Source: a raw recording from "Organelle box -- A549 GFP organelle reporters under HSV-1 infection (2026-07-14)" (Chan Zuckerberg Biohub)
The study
Live human lung adenocarcinoma A549 cells, each well carrying one GFP-tagged organelle marker (six in all), are filmed uninfected or with mCherry-tagged herpes simplex virus 1 (HSV-1) at MOI 3. The collection allows organelles and cell state to be compared between conditions.

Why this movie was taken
It is one of 32 infected fields (wells C1, D1) for the marker NCLN; 16 uninfected fields (wells A1, B1) are controls. It was not chosen for what it shows and may be uneventful. Top left: GFP-NCLN, endoplasmic reticulum marker, maximum projection that may not span the cells' whole depth. Top right: label-free phase reconstructed from brightfield, one plane. Bottom left: viral mCherry, which fills infected cells, one plane. Bottom right: Hoechst (DNA), one plane. Spinning-disk confocal, 0.351 µm per pixel. Six frames at 0, 3, 6, 9, 12 and 15 h after virus was added; cells can move, divide or detach unseen between frames. Fluorescence is reduced in size, gamma 0.7, fixed contrast; the brightest parts can saturate. Bleaching, drift and focus are uncorrected.

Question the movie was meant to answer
Do the ER reporter, cell shape, nuclear DNA stain and viral mCherry signal change over 15 h after virus addition, and if so when and in which cells?

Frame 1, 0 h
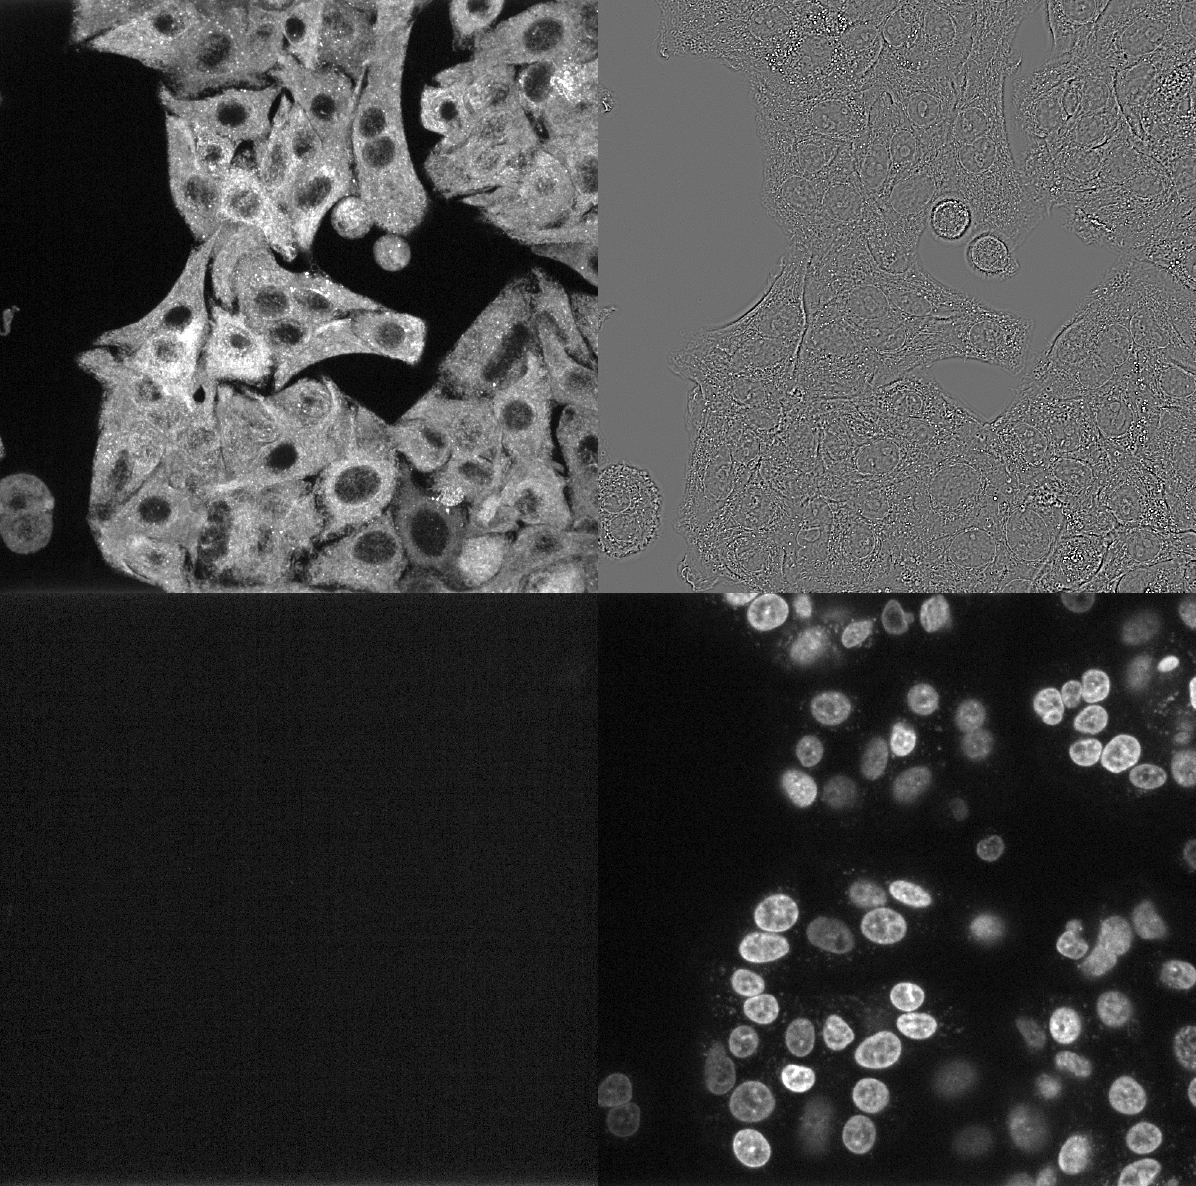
These A549 cells are lung adenocarcinoma epithelium, growing as adherent islands with open gaps between them. NCLN (nicalin) is an ER membrane protein that, from other work, acts with NOMO and TMEM147 at ribosome-bound translocons, where multipass membrane proteins are inserted [PMC7505659], so GFP-NCLN maps the membrane network that makes the cell's membrane proteins. HSV-1 would draw on that machinery: its capsids deliver DNA to the nucleus, viral genes are expressed in waves, its glycoproteins are made in the ER, and new capsids leave through the nuclear envelope, which is continuous with the ER. The experiment asks how the ER, chromatin and cell shape change as that program runs, with mCherry marking cells that express viral genes.

At 0 h the population looks uninfected. No cell shows mCherry above background, as expected before viral protein accumulates; this does not show whether virus has entered. The ER fills flat, spread cytoplasm out to the margins, excludes the nuclei, and is denser around some of them. Reporter level varies between neighbours, so later changes must be judged cell by cell. Most nuclei are oval with textured interphase chromatin; the dim, blurred ones probably lie outside the Hoechst plane. Two round cells in a gap, and a rounded pair of abutting cells at the island's outer side, are already poorly spread, so rounding alone will not prove infection. A granular, blebbed NCLN body also already sits on the lower island beside a dim-NCLN cell, probably a dead cell or its remains, so such bodies need not come from the virus.

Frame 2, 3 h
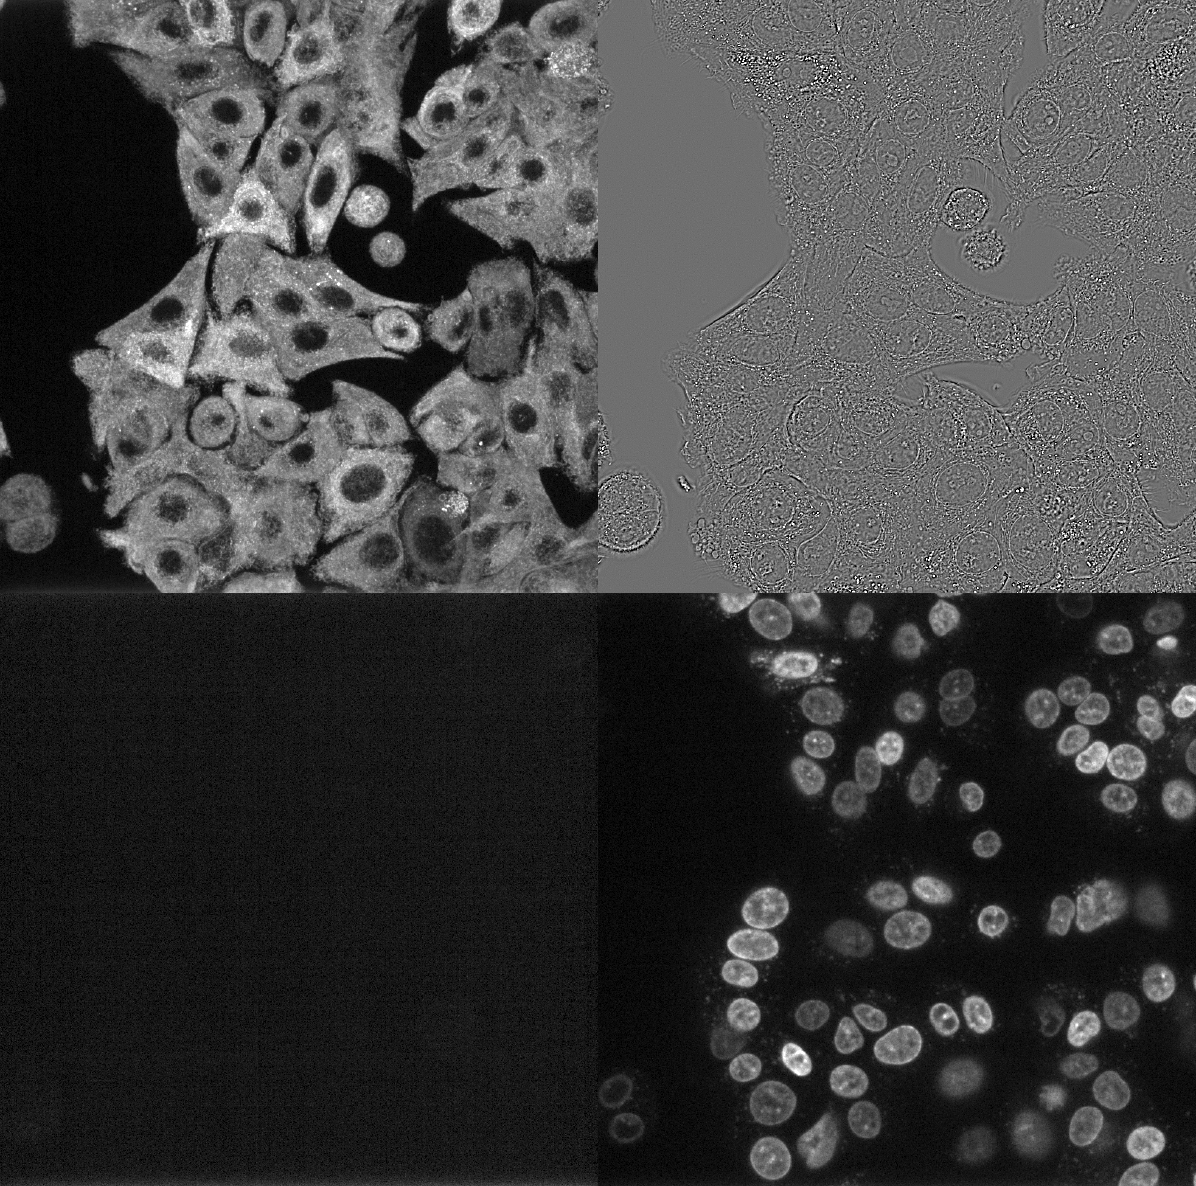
At 3 h the infection is almost silent by the reporter: no cell is clearly bright with mCherry. Only the faintest cell-shaped traces rise above background, over the rounded pair of cells outside the island, over a cell with irregular, ring-like DNA in the right-hand island and at the field's upper edge. In other HSV-1 infections viral transcription factors already form nuclear foci by 2 h [PMC6832731], so virus may be at work before enough mCherry has accumulated and matured to see.

Meanwhile the epithelium is rearranging without shrinking: cells still cover about 72% of the field, as at 0 h. The cell at the tip of the central peninsula has drawn in to a compact, round body, while neighbouring cells have narrowed the gap toward the opposite island. Rounded cells also stand out within the lower island. This could be normal motility or early loss of adhesion. NCLN still fills the cytoplasm around dark nuclei, without evident ER collapse.

Many nuclei look a little smoother, but strongly hollow nuclei are no commoner than at 0 h or in uninfected fields, so there is no population-wide chromatin response yet. A few cells stand apart: the rounded pair has gone from filled to ring-like DNA, and the newly compact tip cell has a DNA ring. Chromatin pushed outward would do this, but so would a changed Hoechst plane, so in these cells it is a candidate early effect.

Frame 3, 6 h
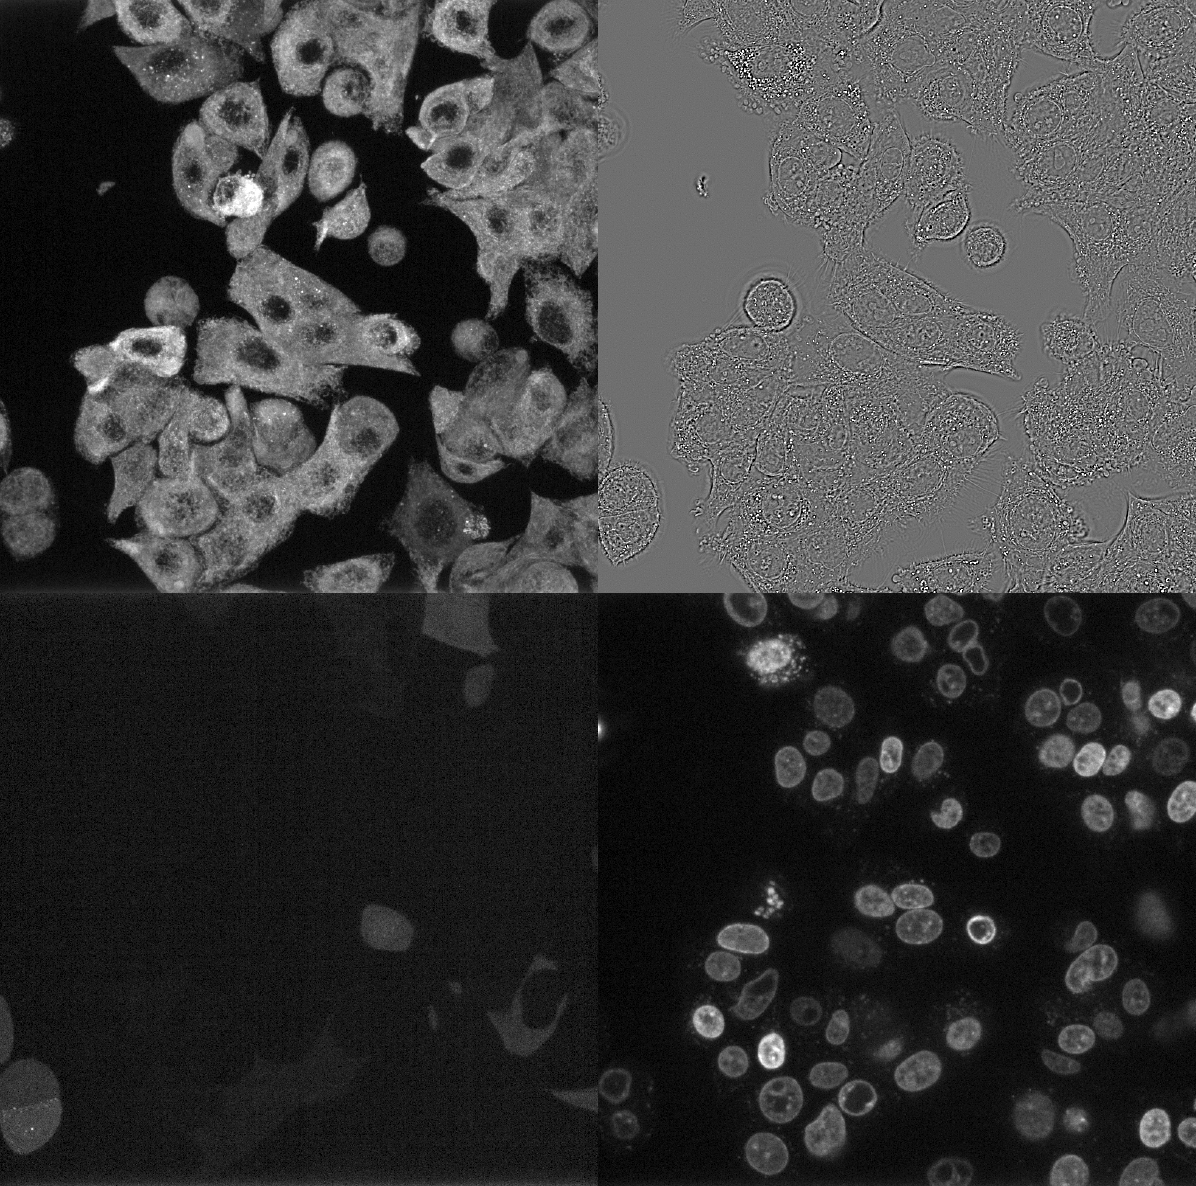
Viral gene expression has now crossed the detection threshold in a minority of cells: mCherry is detectable in about a dozen, roughly one nucleus in seven, including the rounded pair outside the island (one of the two is the strongest in the field), the compact cell at the peninsula tip, a cell curled around an mCherry-negative neighbour in the right-hand island and a faint spread cell in the lower island. The rounded pair carries two different mCherry levels meeting at a sharp line, so these are separate cells that began at different times or rates. In other HSV-1 infections too, onset varies between cells by more than 3 h [PMC5671993]; viral dose and how fast each cell starts the program probably both contribute.

Several mCherry-positive cells, including the pair, the tip cell and the lower spread cell, also have hollow, rim-like DNA. That match weakens focus as the sole explanation and suggests expanding viral replication compartments pushing host chromatin outward, as known for HSV-1 [PMC6832731].

The epithelium is loosening more widely: cells have contracted, rounded and opened gaps, and cover has dropped from about 72% to 62% of the field. Uninfected fields keep or gain cover over the same hours, so this retraction probably follows exposure to virus, although many retracting cells have no detectable mCherry; their expression may be subthreshold or they may be reacting to neighbours. One round cell beside the lower island has clumped, scattered DNA but no mCherry, consistent with death or mitosis. NCLN still surrounds most nuclei; its brightening in a few contracted cells probably reflects ER packed into thicker cytoplasm.

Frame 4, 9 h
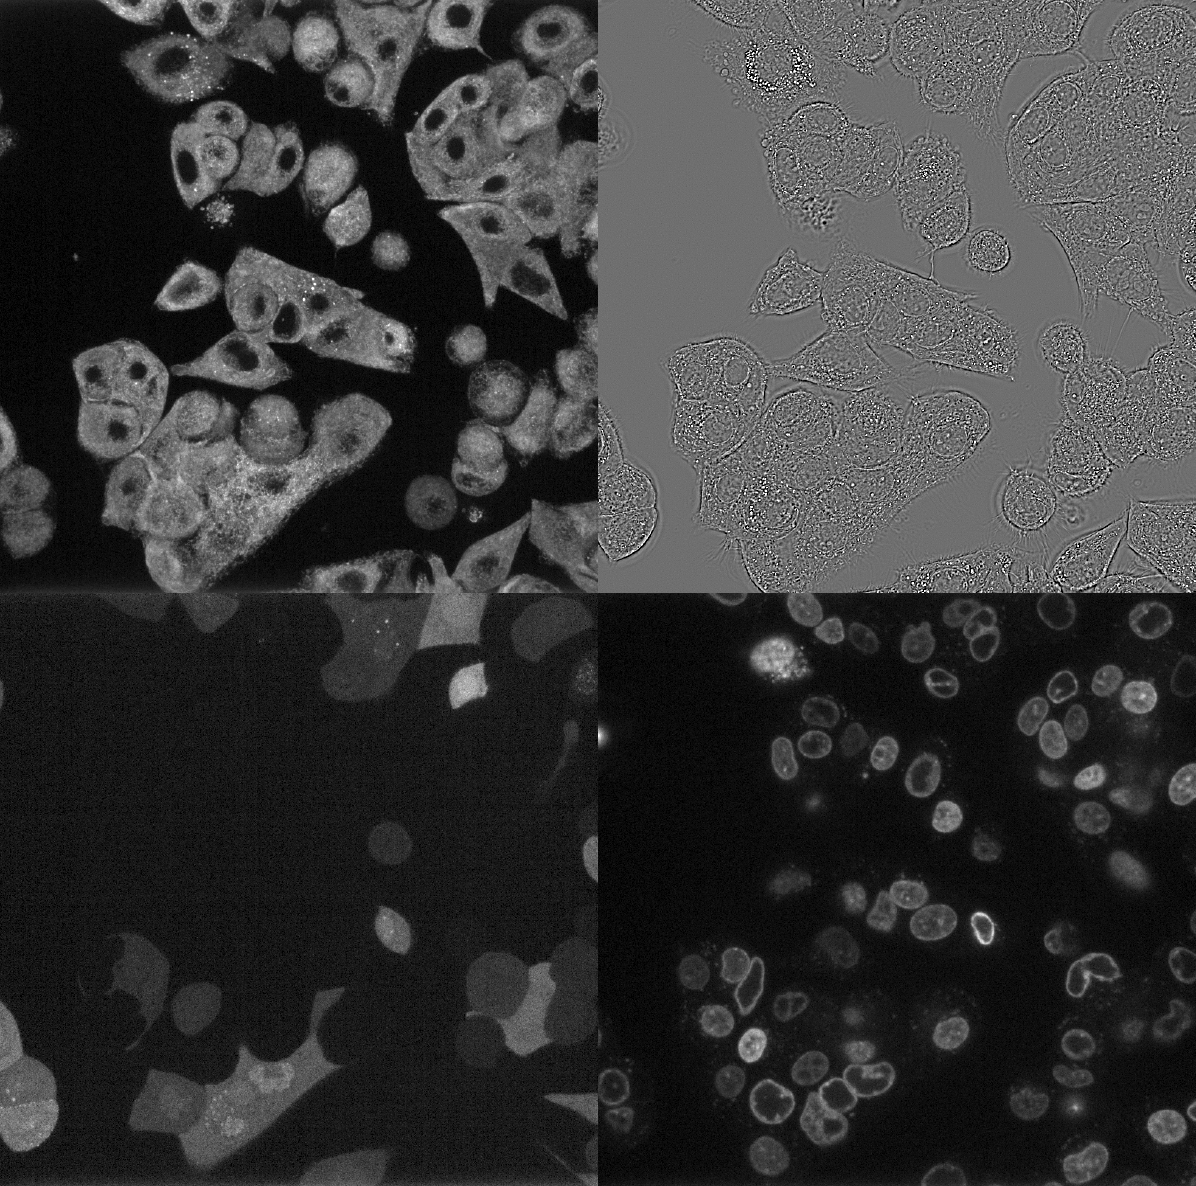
The infection has moved from a small minority to about a third of the population: roughly twenty cells now carry mCherry, and most of the earlier positives are brighter, so viral protein is accumulating while slower cells cross threshold. Chromatin follows the same cells: nuclei in mCherry-positive cells are mostly rimmed, while nuclei in negative cells are mostly still filled.

In the lower island, the spread positive cell contains several clustered nuclei whose DNA is pushed into thick, irregular rims, with mCherry concentrated inside at least two of them. The mCherry-negative cell beside it keeps filled, textured chromatin. This strengthens the replication-compartment reading. Shared mCherry around clustered nuclei could mean virus-driven fusion, but no boundary was seen dissolving, and a faint, even mCherry signal already spanned several nuclei here at 6 h. Any joining therefore came early, or the cell was multinucleate beforehand.

NCLN persists throughout that cell, coarser and more mesh-like, so the ER is probably remodelled rather than lost. Retraction continues, with cover down to about 52% of the field, and a dim-NCLN spread cell has rounded with almost no mCherry, so rounding still does not track the reporter within this field.

The round cell with clumped DNA is gone. A bright-NCLN cell with an intact nucleus now lies there, possibly a neighbour that moved, so whether the round cell divided, died or detached is unknown. A blebbed body with weak DNA signal has appeared below the upper island and is probably a dying cell.

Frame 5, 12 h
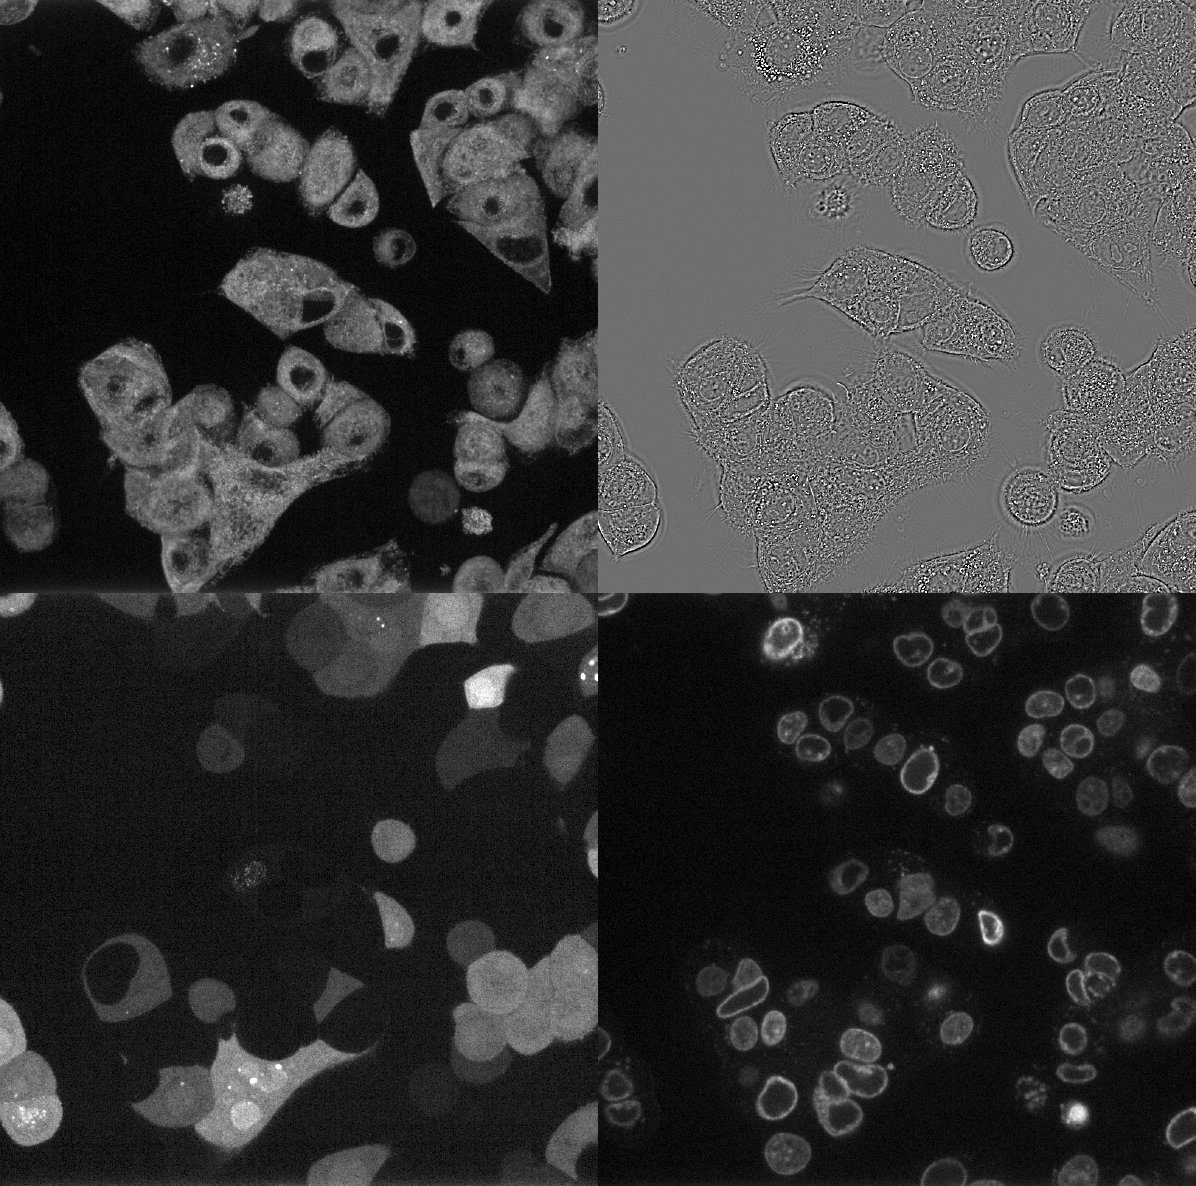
The infection now reaches the majority: about two thirds of nuclei lie in mCherry-positive cells, roughly twice the share at 9 h, the cluster beside the lower island has brightened almost together, and earlier positives keep accumulating viral protein. The new positives could be slow starters from the inoculum or, by now, secondary infections; the frames cannot separate these.

Nuclei are becoming visible viral workplaces, and about a third now have strongly rimmed DNA. In the lower island's multinucleate cell, mCherry fills one DNA-rimmed nucleus and forms intense foci around others. A barely positive peninsula cell shows mCherry specks within its hollow nucleus, so nuclear foci can precede strong whole-cell signal. They may mark replication or capsid-assembly sites, depending on the unstated tag. At the peninsula tip, DNA is pressed into a thick, closed, D-shaped rim.

NCLN persists even in strongly positive cells, at about the level of mCherry-negative ones, so the ER network is not being dismantled. One lower-island mCherry-positive cell now completely encircles a negative cell with its own nucleus and ER, through overlap or engulfment. Beside the right-hand cluster, the rounded dim-NCLN cell has become faintly mCherry-positive and its DNA has broken into separate clumps, as in mitotic entry or an abnormal nucleus. The blebbed body next to it has intensely condensed DNA and is probably dead, but a similar body has lain there since 0 h, so infection need not have killed it.

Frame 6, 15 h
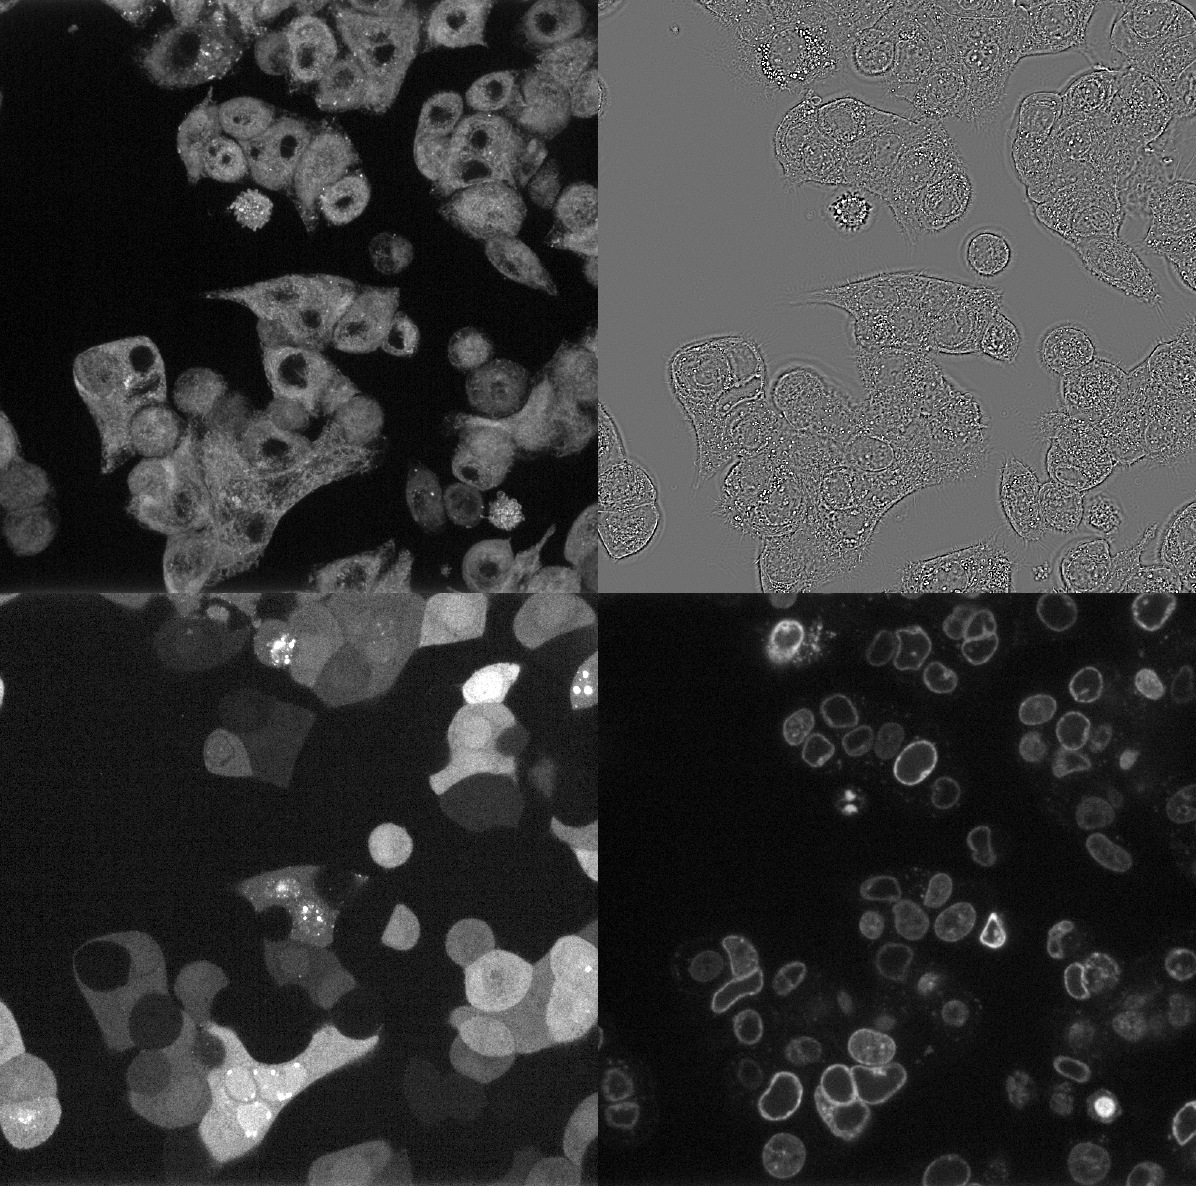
The infection now dominates: about four fifths of nuclei lie in mCherry-positive cells and positive cells keep brightening, yet the infected epithelium remains attached. The peninsula cell that began with nuclear specks now has mCherry throughout, with coarse foci over two nuclei. This supports nuclear foci preceding whole-cell signal; the shared signal could mean fusion or a binucleate cell. A right-island cell rises from dim to strongly positive beside an earlier strong positive, and new foci appear over a hollow nucleus in the upper island, so progression remains staggered.

In the lower island's multinucleate cell, mCherry fills several DNA-rimmed nuclei, while NCLN becomes streaky, especially along its spread arm. The ER is probably being reorganised, perhaps along microtubules, rather than lost.

Beside the lower-right cluster, the round cell with clumped DNA at 12 h has been replaced by two adjoining cells, both faintly mCherry-positive and both with patchy, clumped DNA. Division is plausible, but the cell was already round at 9 h and the DNA is still clumped, so mitosis does not fully explain it. The peninsula and lower island have touched again, so local contacts can re-form, but cover is still only about 47% of the field, so the epithelium has stopped shrinking rather than recovered. Two blebbed bodies contain condensed DNA, one of them at the site of a body present since 0 h; widespread lysis is not evident, and the encircled cell remains mCherry-negative.

